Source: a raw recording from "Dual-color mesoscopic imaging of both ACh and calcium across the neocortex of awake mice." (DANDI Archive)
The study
The authors image acetylcholine (ACh) and calcium together across the dorsal neocortex of awake, head-fixed mice on a wheel, while tracking running, pupil and face, in spontaneous, visual-stimulus and air-puff sessions.

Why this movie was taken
It is one of many recordings, not chosen for its content, collected to relate ACh to behavioural state and cortical activity. Adult C57BL/6J mouse grabAM08, AAV9-injected as a pup; widefield through intact skull, no single cells resolved. Left panel: ACh3.0 (extracellular ACh); right: simultaneous jRCaMP1b (neuronal calcium). Both hemispheres, anterior up (may be rotated or mirrored); midline masked. Grey is haemodynamically corrected dF/F, brighter is higher: ACh -2.1 to +3.3%, calcium -2.2 to +3.4%. 200 frames, 0 to 59.7 s, 0.3 s apart, each averaging three; filtered and smoothed. No spatial scale; no added motion or bleaching correction. Small gratings (20 degrees), about 2 s each, start at 3.8 s (10% contrast), 10.9 (2%), 17.9 (100%), 24.9, 32.0 and 39.0 (5%), 46.0 (50%) and 53.1 (5%). Wheel speed is zero throughout; pupil area is mostly 23-65% of session median, but 99% at 27-30 s and 77% at 30-33 s.

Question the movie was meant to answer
How do ACh and calcium signals vary over space and time, and do they change with the gratings or with behavioural state?

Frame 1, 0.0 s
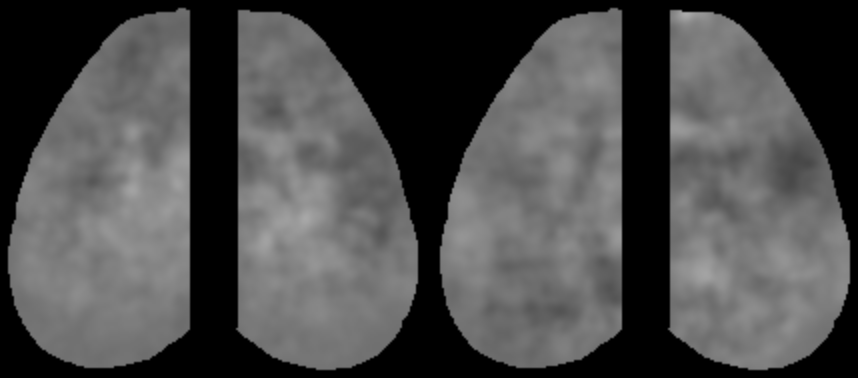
The dorsal cortex of this awake, stationary mouse is near baseline before any grating, with ACh and neuronal calcium both showing only shallow, patchy variation. Basal forebrain cholinergic neurons supply most cortical ACh through long, branching axons. ACh3.0, a membrane sensor built on a muscarinic receptor, reports the transmitter reaching the extracellular space, while jRCaMP1b reports calcium entering neurons as they fire, pooled over many cell bodies and processes. In other work, arousal and movement raise cortical ACh, which acts on muscarinic and nicotinic receptors to shift excitability and network synchrony; pupil size and running track that state. Gratings should instead drive the thalamus and then visual cortex at the back of the hemisphere, so the test is whether responses stay local or spread with arousal.

Here ACh is slightly higher in medial and central-to-posterior cortex than in frontal cortex and one lateral margin. Calcium has a different mosaic, with a low patch in lateral cortex of one hemisphere and weaker lows in the opposite posterior cortex, so the two signals are not copies of each other. The still wheel and generally small pupil fit quiet, low-arousal wakefulness. Some of this fine mottling is probably noise, and one frame cannot separate it from spontaneous activity.

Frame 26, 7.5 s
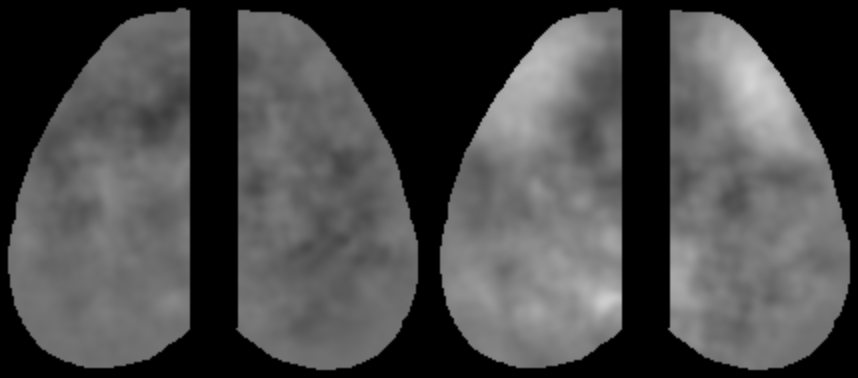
Neurons in matching areas of the two hemispheres are firing together in brief, shifting bouts, while ACh shows no matching rise. Calcium rises in central and posterior cortex at 2.4-2.7 s, then at 3.6 s in two intense, mirror-image lateral patches with weaker medial frontal partners. By 4.2 s the lateral patches are below baseline. At 6.0 s calcium rises broadly, strongest in anterolateral frontal cortex, which stays high until 6.6 s (about +2%), lapses to near baseline at 7.2 s and is active again now, so this is a repeating bout rather than one decaying response. Callosal axons and shared thalamic input probably produce the symmetry. The lateral and medial frontal pairing resembles the whisker sensory-motor coupling known from other work, and the anterolateral activity could reflect orofacial movement, possible with a still wheel.

The lateral burst precedes the 3.8 s grating, so that stimulus did not cause it, and the 10% contrast evokes no clear response in visual cortex. The frontal bout starts just after the grating ends, but it is centred far from visual cortex. ACh instead dips in central cortex at 3.6-5.4 s, on both sides but about twice as deeply in one, then recovers. This could be reduced release, though residual haemodynamics could contribute.

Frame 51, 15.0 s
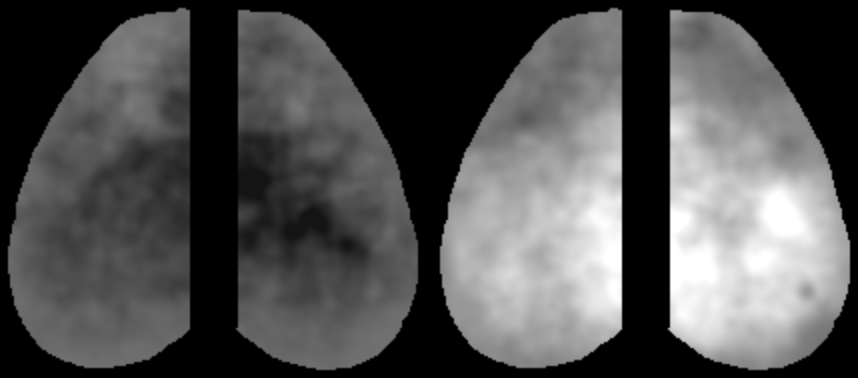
Neurons across the central and posterior cortex of both hemispheres now fire together in pulses that recur every 0.5-0.9 s, while extracellular ACh there has fallen. Early on, calcium still shifts between areas. Anterolateral frontal cortex peaks again at 7.8 s, a broad rise follows at 8.7 s, and ACh then climbs in both hemispheres alike, peaking at 9.0 s (about 1.5% centrally). Paired anterolateral bands return at 9.9 s and are well below baseline by 11.1-11.4 s, while medial frontal cortex is active. Broad calcium pulses come at 12.3, 13.2 and 13.8 s, with troughs between, and the strongest is now, especially posteromedially and in a lateral patch of one hemisphere.

The first broad pulse comes 1.4 s into the 2% grating, but it is strongest beside the midline and the pulses continue after the grating ends, so vision probably did not drive them. With the small pupil and still wheel, lower cholinergic tone probably favours large-scale synchrony, as in other work on low-arousal states. However, ACh slips below baseline only from about 12.9 s, alongside the pulses rather than clearly before them, so causation is unproven. Activity-driven blood flow, incompletely corrected, could also darken ACh3.0, although the ACh low and the calcium high match only partly.

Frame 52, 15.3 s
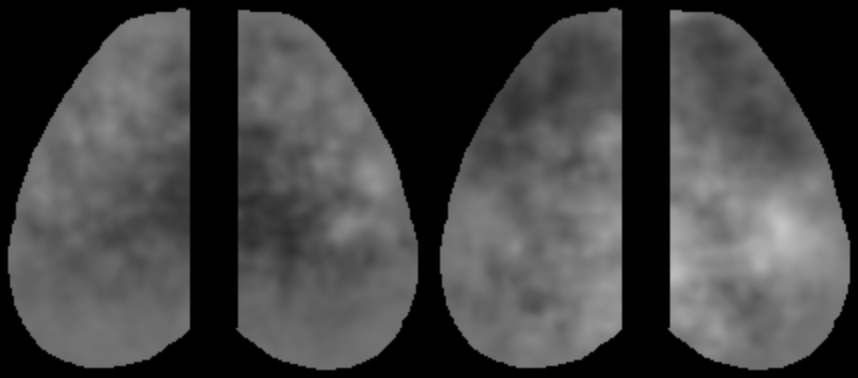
Neurons across both hemispheres drop out of a strong shared pulse, and extracellular ACh partly recovers. Within 0.3 s calcium falls from its peak to modestly raised or near-baseline levels in central and posterior cortex, and frontal cortex falls below baseline. One hemisphere's lateral patch falls too but remains the highest area, with a weaker posteromedial remnant. ACh rises over much of the cortex, leaving a shallower medial-central low.

No grating begins or ends here. The dips at 12.6, 13.5 and 14.4 s were each followed by renewed firing within 0.3-0.6 s, so this is probably another trough of an internally generated rhythm, with recurrent excitation failing or inhibition taking over for a moment, rather than the end of the active period. The fall is steep for jRCaMP1b, whose signal takes about 0.5 s to halve after firing stops in single visual-cortex neurons (PMC4846379), so residual haemodynamics, motion or filtering may exaggerate it. The opposite ACh change in the same 0.3 s fits returning cholinergic tone, but could share that artefact; neither signal clearly leads.

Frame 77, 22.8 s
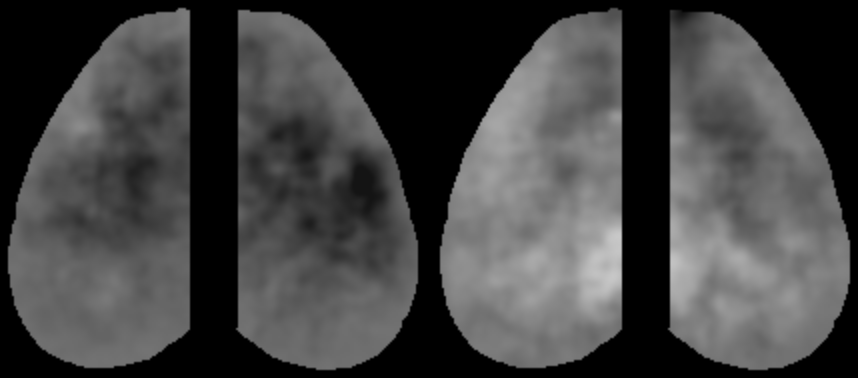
Neurons keep cycling between widespread activation and silence. Firing is back by 15.6 s, strongest posteriorly in the opposite hemisphere to the 15.3 s remnant, and peaks broadly again at 16.5 s while central ACh is low. By 17.7 s calcium is far below baseline, deepest posteromedially (probably retrosplenial cortex), and ACh has recovered.

The full-contrast grating at 17.9 s evokes no distinct visual-cortex response: posterior calcium stays below baseline for its first second while anterolateral frontal cortex, then medial frontal and lateral cortex, become active, peaking at 18.9 s. ACh rises gently and peaks at 20.4 s (about 1.5% centrally), evenly on both sides, 0.5 s after the grating ends and 0.3 s after a broad calcium pulse, strongest frontally. Because its recovery began before the grating, fluctuating basal forebrain output is at least as likely as a stimulus response. Paired central calcium bands accompany the peak, so the two signals are not simply inverse. Neurons then fall quiet again, deepest frontally at 21.6 s, while ACh drifts down.

Now ACh has dropped in patchy frontal-to-central and lateral cortex, while calcium is highest posteromedially. This mismatch suggests regionally different cholinergic tone, though residual haemodynamics could contribute.

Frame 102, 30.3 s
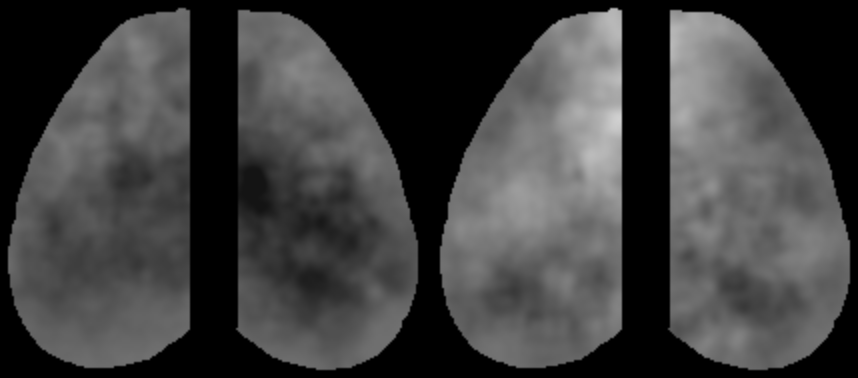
Cholinergic tone recovers during a brief arousal without running, then falls again, while frontal neurons fire in their longest bout so far. ACh is at its lowest at 23.7-24.9 s on both sides (central cortex down to about -1.8%), while posterior calcium is first high at 23.1-23.7 s and then low at 24.0 s, so lower ACh does not always accompany higher firing. Medial frontal and lateral neurons are already active at 24.9 s, when the 5% grating starts, and posteromedial cortex joins by 25.2 s; this wide pattern resembles earlier cycles more than a visual response.

From 25.8 to 28.5 s anterolateral and medial frontal cortex stay mostly active in both hemispheres, peaking above 2% at 27.0 s, as the pupil dilates to 99%. Frontal ACh is already back at baseline and central ACh follows by 29.1 s. Orofacial movement or arousal could engage both, although ACh reaches only about baseline. Calcium is broadly posterior at 28.8 s, then central and strongly one-sided at 29.1 s.

ACh drops again from 29.7 s in central-to-posterior cortex of both hemispheres, only slightly deeper on the side of that last burst. Cholinergic tone may be waning, but blood flow lagging the burst could contribute. Medial frontal neurons peak at 30.0 s and are still the most active, with posterior calcium low.

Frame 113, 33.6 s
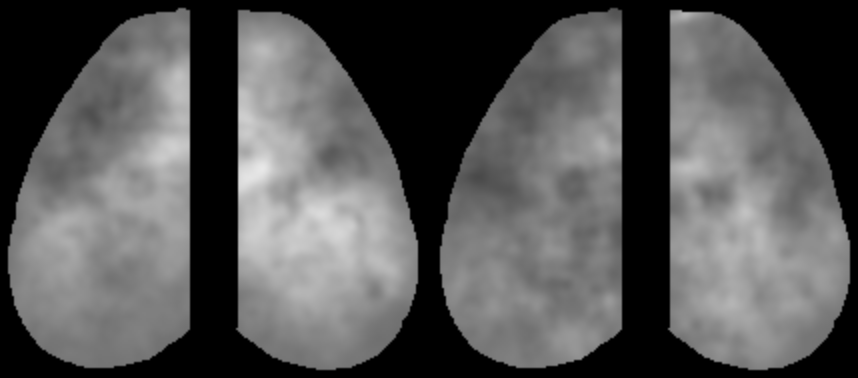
Extracellular ACh rises abruptly in a regional pattern after neurons pass through a broad quiet phase. The bilateral ACh low lifts within 0.3 s at 30.9 s. Calcium meanwhile moves from posterior and lateral cortex at 30.9 s, mainly in one hemisphere, to medial frontal cortex at 31.5-32.1 s, as posteromedial neurons go quiet. By 31.8-32.4 s central and posteromedial calcium is low in both hemispheres, with ACh slightly low in one.

The 5% grating at 32.0 s follows the start of this quieting and evokes no distinct visual-cortex response. By 33.6 s ACh has jumped in medial frontal and central-to-posterior cortex of both hemispheres, more in one (about 1.8 against 1.3% centrally), while anterolateral frontal cortex stays lower. Calcium is modestly raised on the side with more ACh. The same hemisphere gives the larger ACh swings in this mouse's other recordings, so stronger sensor signal there may explain much of the difference. Uneven release is still possible, because nucleus basalis axons stay almost entirely on their own side, whereas diagonal band neurons also cross (PMC5787133). With the pupil small again and the wheel still, a brief cholinergic fluctuation seems likelier than strong arousal, though residual haemodynamics could contribute.

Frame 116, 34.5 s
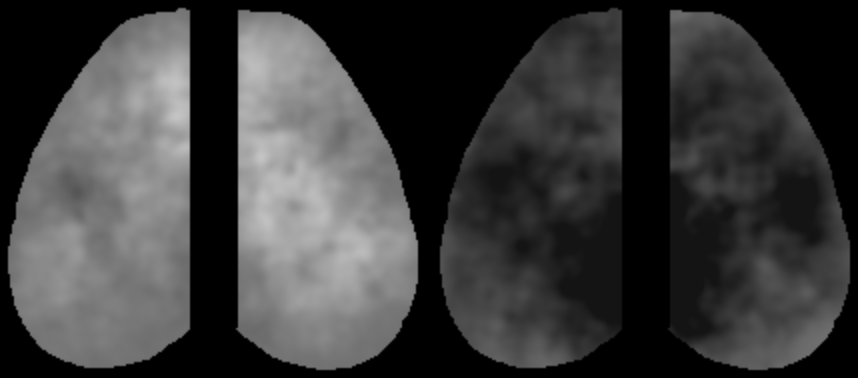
Neurons in both hemispheres fall into a deep, shared quiet phase just after extracellular ACh reaches a brief peak on both sides. ACh crests at 33.9 s along medial frontal to central-posterior cortex (about 2.4 and 3.0% centrally), stays high at 34.2 s, mostly in the stronger hemisphere, and roughly halves by 34.5 s. Release has probably slackened while cholinesterase clears the transmitter.

Calcium first drops at 33.9 s in paired lateral patches and posteromedially on one side. By 34.2 s the posteromedial low (probably retrosplenial) is bilateral, and by 34.5 s nearly all cortex is below baseline, with the deepest areas at the display floor.

ACh leads here by about 0.6 s on both sides, so it could recruit inhibition or dampen recurrent excitation. But posterolateral cortex, where ACh was also high, stays active until 34.2 s and quiets least, so a shared network down-phase that merely follows the same state change remains possible. The 5% grating ends near 34.0 s, but visual cortex is relatively spared, arguing against an offset response. Such a fast fall could include residual haemodynamics or motion.

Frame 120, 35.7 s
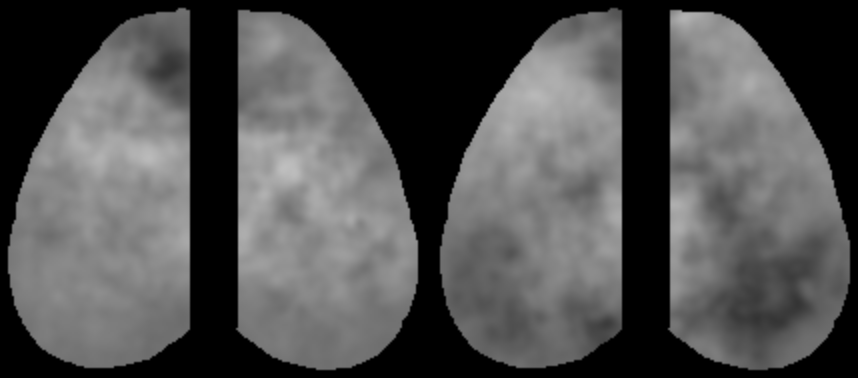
Neurons leave the shared quiet phase in stages, with anterolateral frontal cortex activating before the rest, while central ACh begins to climb again. The deepest silence lifts within 0.3 s, but calcium stays low centrally and posteriorly until 35.4 s, when anterolateral bands rise sharply in both hemispheres, more in one. By 35.7 s those bands are still raised and calcium is modestly raised across central and posteromedial cortex, while posterolateral cortex, probably including visual areas, is now lowest, especially in one hemisphere.

The same anterolateral pair was active near 6.0, 7.8, 9.9, 20.1 and 27.0 s, so this looks like a recurring bilateral motor network, possibly engaged by licking or whisking. No grating is on, making a sensory trigger from the screen unlikely.

ACh finishes fading by 34.8 s, then rises in central cortex to about 1.2% on both sides, now evenly, while a medial frontal low deepens in one hemisphere. This slow rise starts before the frontal burst and continues through it, so cholinergic tone and the burst could share an arousal-related input, though central ACh rises where calcium is still low and residual blood volume changes after the silence could contribute.

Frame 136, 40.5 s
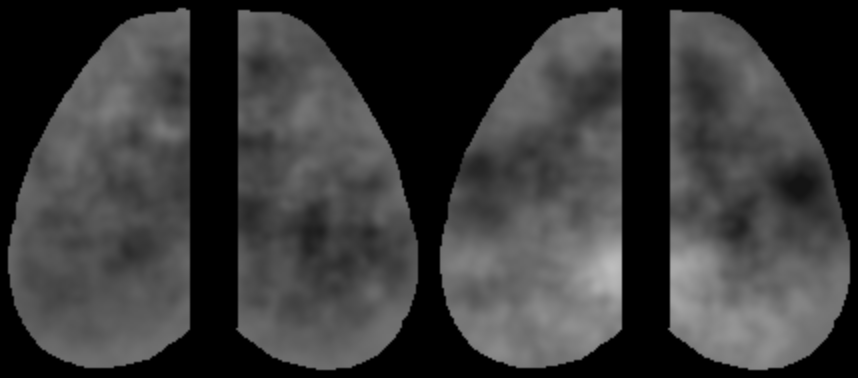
Cholinergic tone drains away over about 3 s while neurons pass through several faster active and quiet phases. ACh in central cortex reaches a modest, even crest at 36.3 s (about 1.5%), falls steadily from 36.6 s, crosses baseline near 38 s and is now about -0.8% in central-to-posterior cortex of both hemispheres, fitting reduced basal forebrain output with the pupil small.

At 36.9-37.2 s neurons fall into another deep quiet phase, starting frontally and deeper in central cortex of one hemisphere. It comes less than a second after the ACh crest, as the silence at 34.5 s followed a larger one, so ACh may favour quieting. But another deep silence, strongest posteromedially, comes at 38.7 s with ACh slightly below baseline, so a crest is not required. Between them calcium rises in one lateral patch at 38.1 s and in central cortex of both hemispheres at 38.4 s. It is now raised posteromedially on both sides (probably retrosplenial), with lateral and medial frontal cortex low.

The 5% grating began at 39.0 s. At 39.9 s calcium rises briefly in posterolateral cortex on both sides, perhaps including visual areas, but frontal cortex rises with it and the rise is gone in 0.3 s, so a visual response cannot be claimed.

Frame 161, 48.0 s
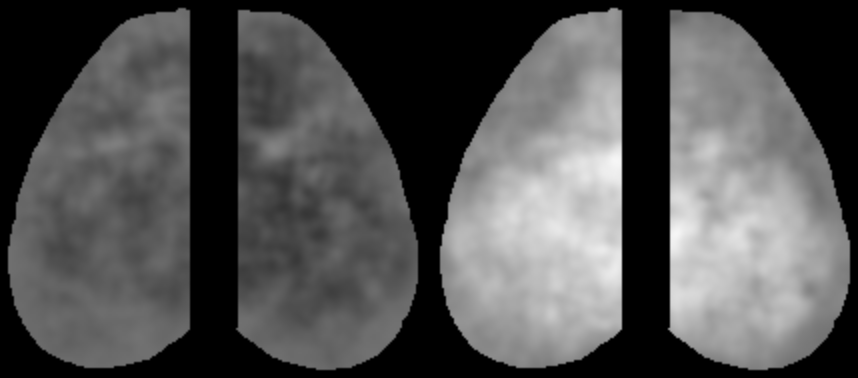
Neurons across both hemispheres return to large, synchronous cycles of activity and silence, each lasting about a second. Calcium plunges over most of the cortex at 40.8 s, is high posteriorly at 41.1-41.7 s, low at 42.0 s, high at 42.6 s, low at 43.5 s and broadly high at 44.4 s. By 45.6 s it is at the display floor medially and posteromedially. Anterolateral frontal cortex then fires first at 45.9 s and, at 47.1 s, in its strongest bout so far (about 3% on both sides), before most of central and posterior cortex is active again now.

The 50% grating began at 46.0 s, yet posterolateral cortex, probably visual, stays below baseline until 46.8 s, and the first frontal rise precedes the grating. The later rise is far too widespread to assign to vision; with the still wheel and small pupil, low-arousal recurrent synchrony is likelier, and orofacial movement could drive the frontal bouts.

ACh stays below baseline on both sides through the cycles at 40.8-43.5 s, lowest in medial frontal cortex near 41.4-42.3 s, then recovers toward baseline near 44.7 and 47.7 s, more fully in one hemisphere. It is low in both active and quiet phases, so slow cholinergic output probably sets a background for the faster rhythm. Within this, ACh often steps down as calcium jumps up, as now, where an imperfectly corrected shared signal could contribute.

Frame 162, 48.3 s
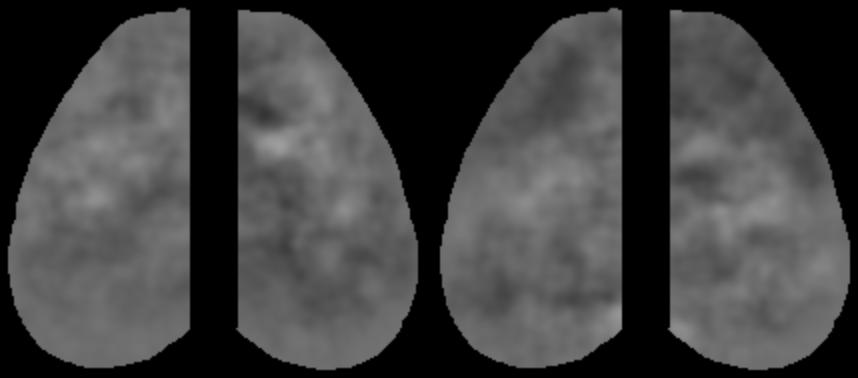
Neurons in both hemispheres drop out of the shared active phase together, and extracellular ACh partly recovers at the same moment. Within 0.3 s calcium falls from strongly raised to near baseline in central and posterior cortex and below it frontally. The fall has not reached the deep silence seen at 45.6 s. It resembles the brief trough at 15.3 s, after which firing resumed within 0.3 s, so recurrent excitation has probably paused through inhibition or adaptation rather than ended the active period.

The 50% grating ends at about 48.0 s, but an offset response should centre on visual cortex, and the 15.3 s trough occurred with no stimulus change.

ACh returns to about baseline in one hemisphere and frontally in the other, whose posterior cortex stays lower. The difference is small and could reflect uneven sensor signal as much as uneven basal forebrain output. Both changes are faster than expected: jRCaMP1b signals take about 0.5 s to halve in single neurons (PMC4846379), and blood flow is slower still, so a shared correction or motion artefact could contribute. Neither signal clearly leads.

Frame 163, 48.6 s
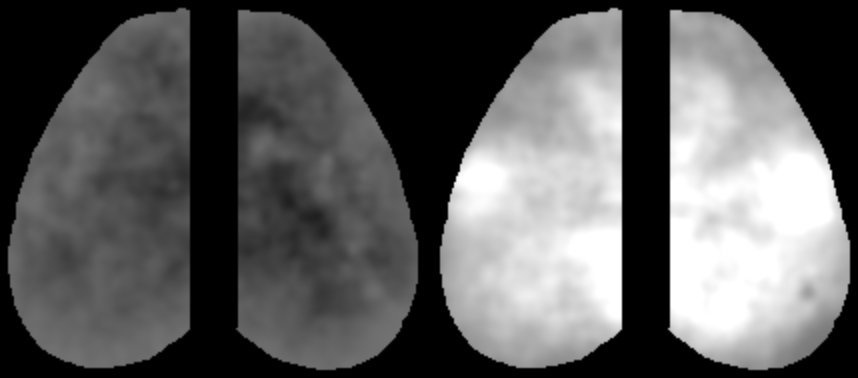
Neurons in both hemispheres fire together again in the strongest burst so far. Within 0.3 s calcium climbs from near baseline to the display ceiling in lateral, posteromedial (probably retrosplenial) and much of central cortex, more extensively in one hemisphere. Medial frontal cortex joins, while anterolateral frontal and far posterior cortex rise less. The paired lateral and medial frontal peaks recall the burst at 3.6 s, probably sensory-motor areas recruited through callosal and thalamic links.

The grating ended about 0.6 s ago, but this extent makes a visual offset response unlikely; with the still wheel and small pupil, a spontaneous synchronous burst fits better.

ACh falls modestly on both sides, to about -1% in central cortex, yet hardly at the lateral calcium peaks. Lower cholinergic output may therefore accompany the burst. Blood flow evoked by this burst would normally lag further, though earlier activity, an imperfect correction or motion could contribute.

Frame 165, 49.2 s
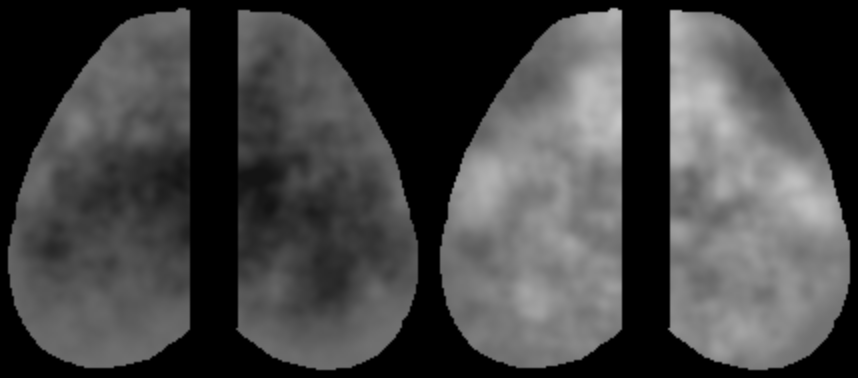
Neurons leave the burst in stages, with the lateral and medial frontal areas staying active longest, while extracellular ACh falls further. By 48.9 s calcium has dropped to modestly raised levels across central and posteromedial cortex, exposing paired lateral peaks and their medial frontal partners. By 49.2 s the lateral peaks have weakened, medial frontal cortex remains raised and anterolateral frontal cortex is near or below baseline. Longer-lasting firing in a coupled sensory-motor network, as at 3.6 s, probably explains this, although the burst's larger lateral signal may simply take longer to decay.

ACh changes little at 48.9 s, then drops at 49.2 s to about -1.5% in central cortex of both hemispheres. Unlike at 15.3 and 48.3 s, ACh does not recover as calcium falls, which argues against a strictly instantaneous inverse link. Waning basal forebrain output fits the small pupil, but a low arriving about 0.6 s after the burst is also what lagging blood flow would produce, even though it does not match the lateral and posteromedial calcium peaks. Far posterior cortex stays near baseline, but the sensor responds weakly there throughout, so that sparing says little about release.

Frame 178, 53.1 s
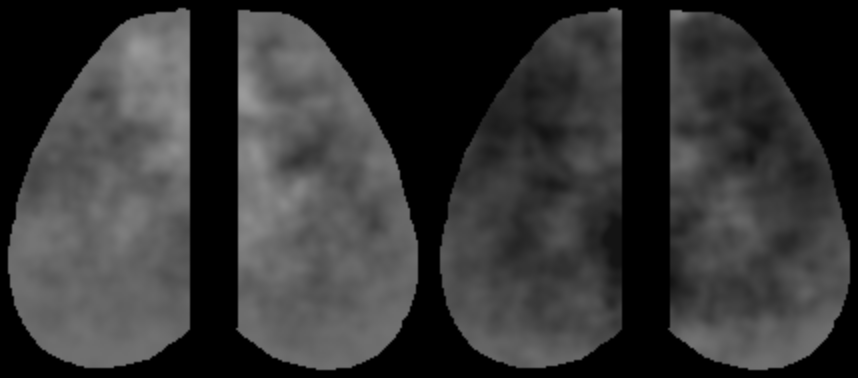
Cholinergic tone reaches its lowest level of this episode, recovers over about 1.5 s, and neurons then fall into a shared quiet phase. ACh falls in medial central-to-posterior cortex of both hemispheres, to the display floor in places, at 49.8 s and stays low until 51.0 s. Over the same period calcium goes quiet at 49.5 s, surges posteriorly at 49.8 s, subsides, and then rises in the second-strongest burst yet at 51.3-51.6 s, covering central, lateral and posterior cortex. ACh is therefore tracking the whole active period more than each pulse. This suits a slow lull in basal forebrain output, but lagging blood flow summed over bursts would look similar.

ACh is recovering by 51.9 s and near baseline at 52.5 s, even as central and lateral neurons fire again at 52.2-52.5 s, so the two are not strictly inverse. Neurons go quiet posteriorly at 52.8 s, and by 53.1 s nearly everywhere, now deepest in anterolateral frontal cortex, with far posterior cortex relatively spared. ACh has only just returned to baseline, so it may help end synchrony, but earlier silences at 42.0, 43.5 and 45.6 s came with ACh low, so it is not required. The 5% grating is only just starting, so it cannot explain these changes.

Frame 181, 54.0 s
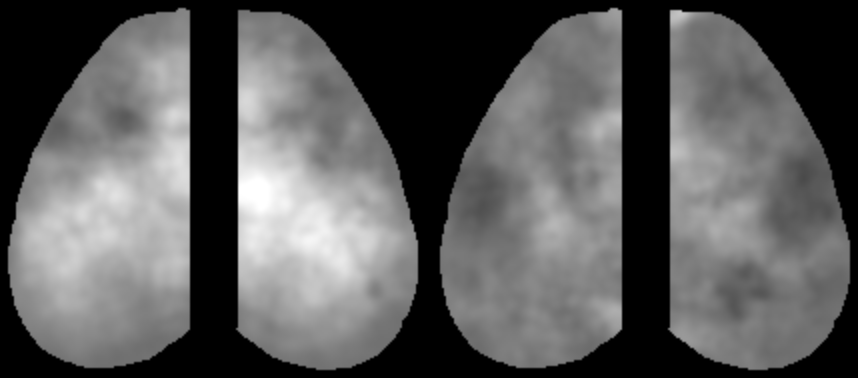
Basal forebrain axons probably release a pulse of ACh across both hemispheres, after neurons have already begun leaving their quiet phase. Calcium recovers roughly front to back: frontal and lateral cortex near baseline by 53.4 s, with the low retreating posteriorly at 53.7 s. ACh dips slightly at 53.4 s and is near baseline at 53.7 s, so ACh did not visibly start this recovery.

By 54.0 s ACh has jumped within 0.3 s in medial frontal and central-to-posterior cortex of both hemispheres (about 1.7 and 2.3% centrally), reaching the display ceiling beside the midline in one; anterolateral frontal cortex is spared, as at 33.6 s. Calcium is only modestly raised medially, with paired lateral lows, so high cholinergic tone does not mean broad firing.

The 5% grating began 0.9 s earlier. The 32.0 s grating was also followed by an ACh pulse, but 1.6-1.9 s after onset, those at 24.9 and 39.0 s were not, and the spread exceeds visual cortex, so a stimulus response is unlikely. With a still wheel and small pupil, a brief cholinergic fluctuation seems likelier, though blood volume falling after the silence could brighten ACh3.0.

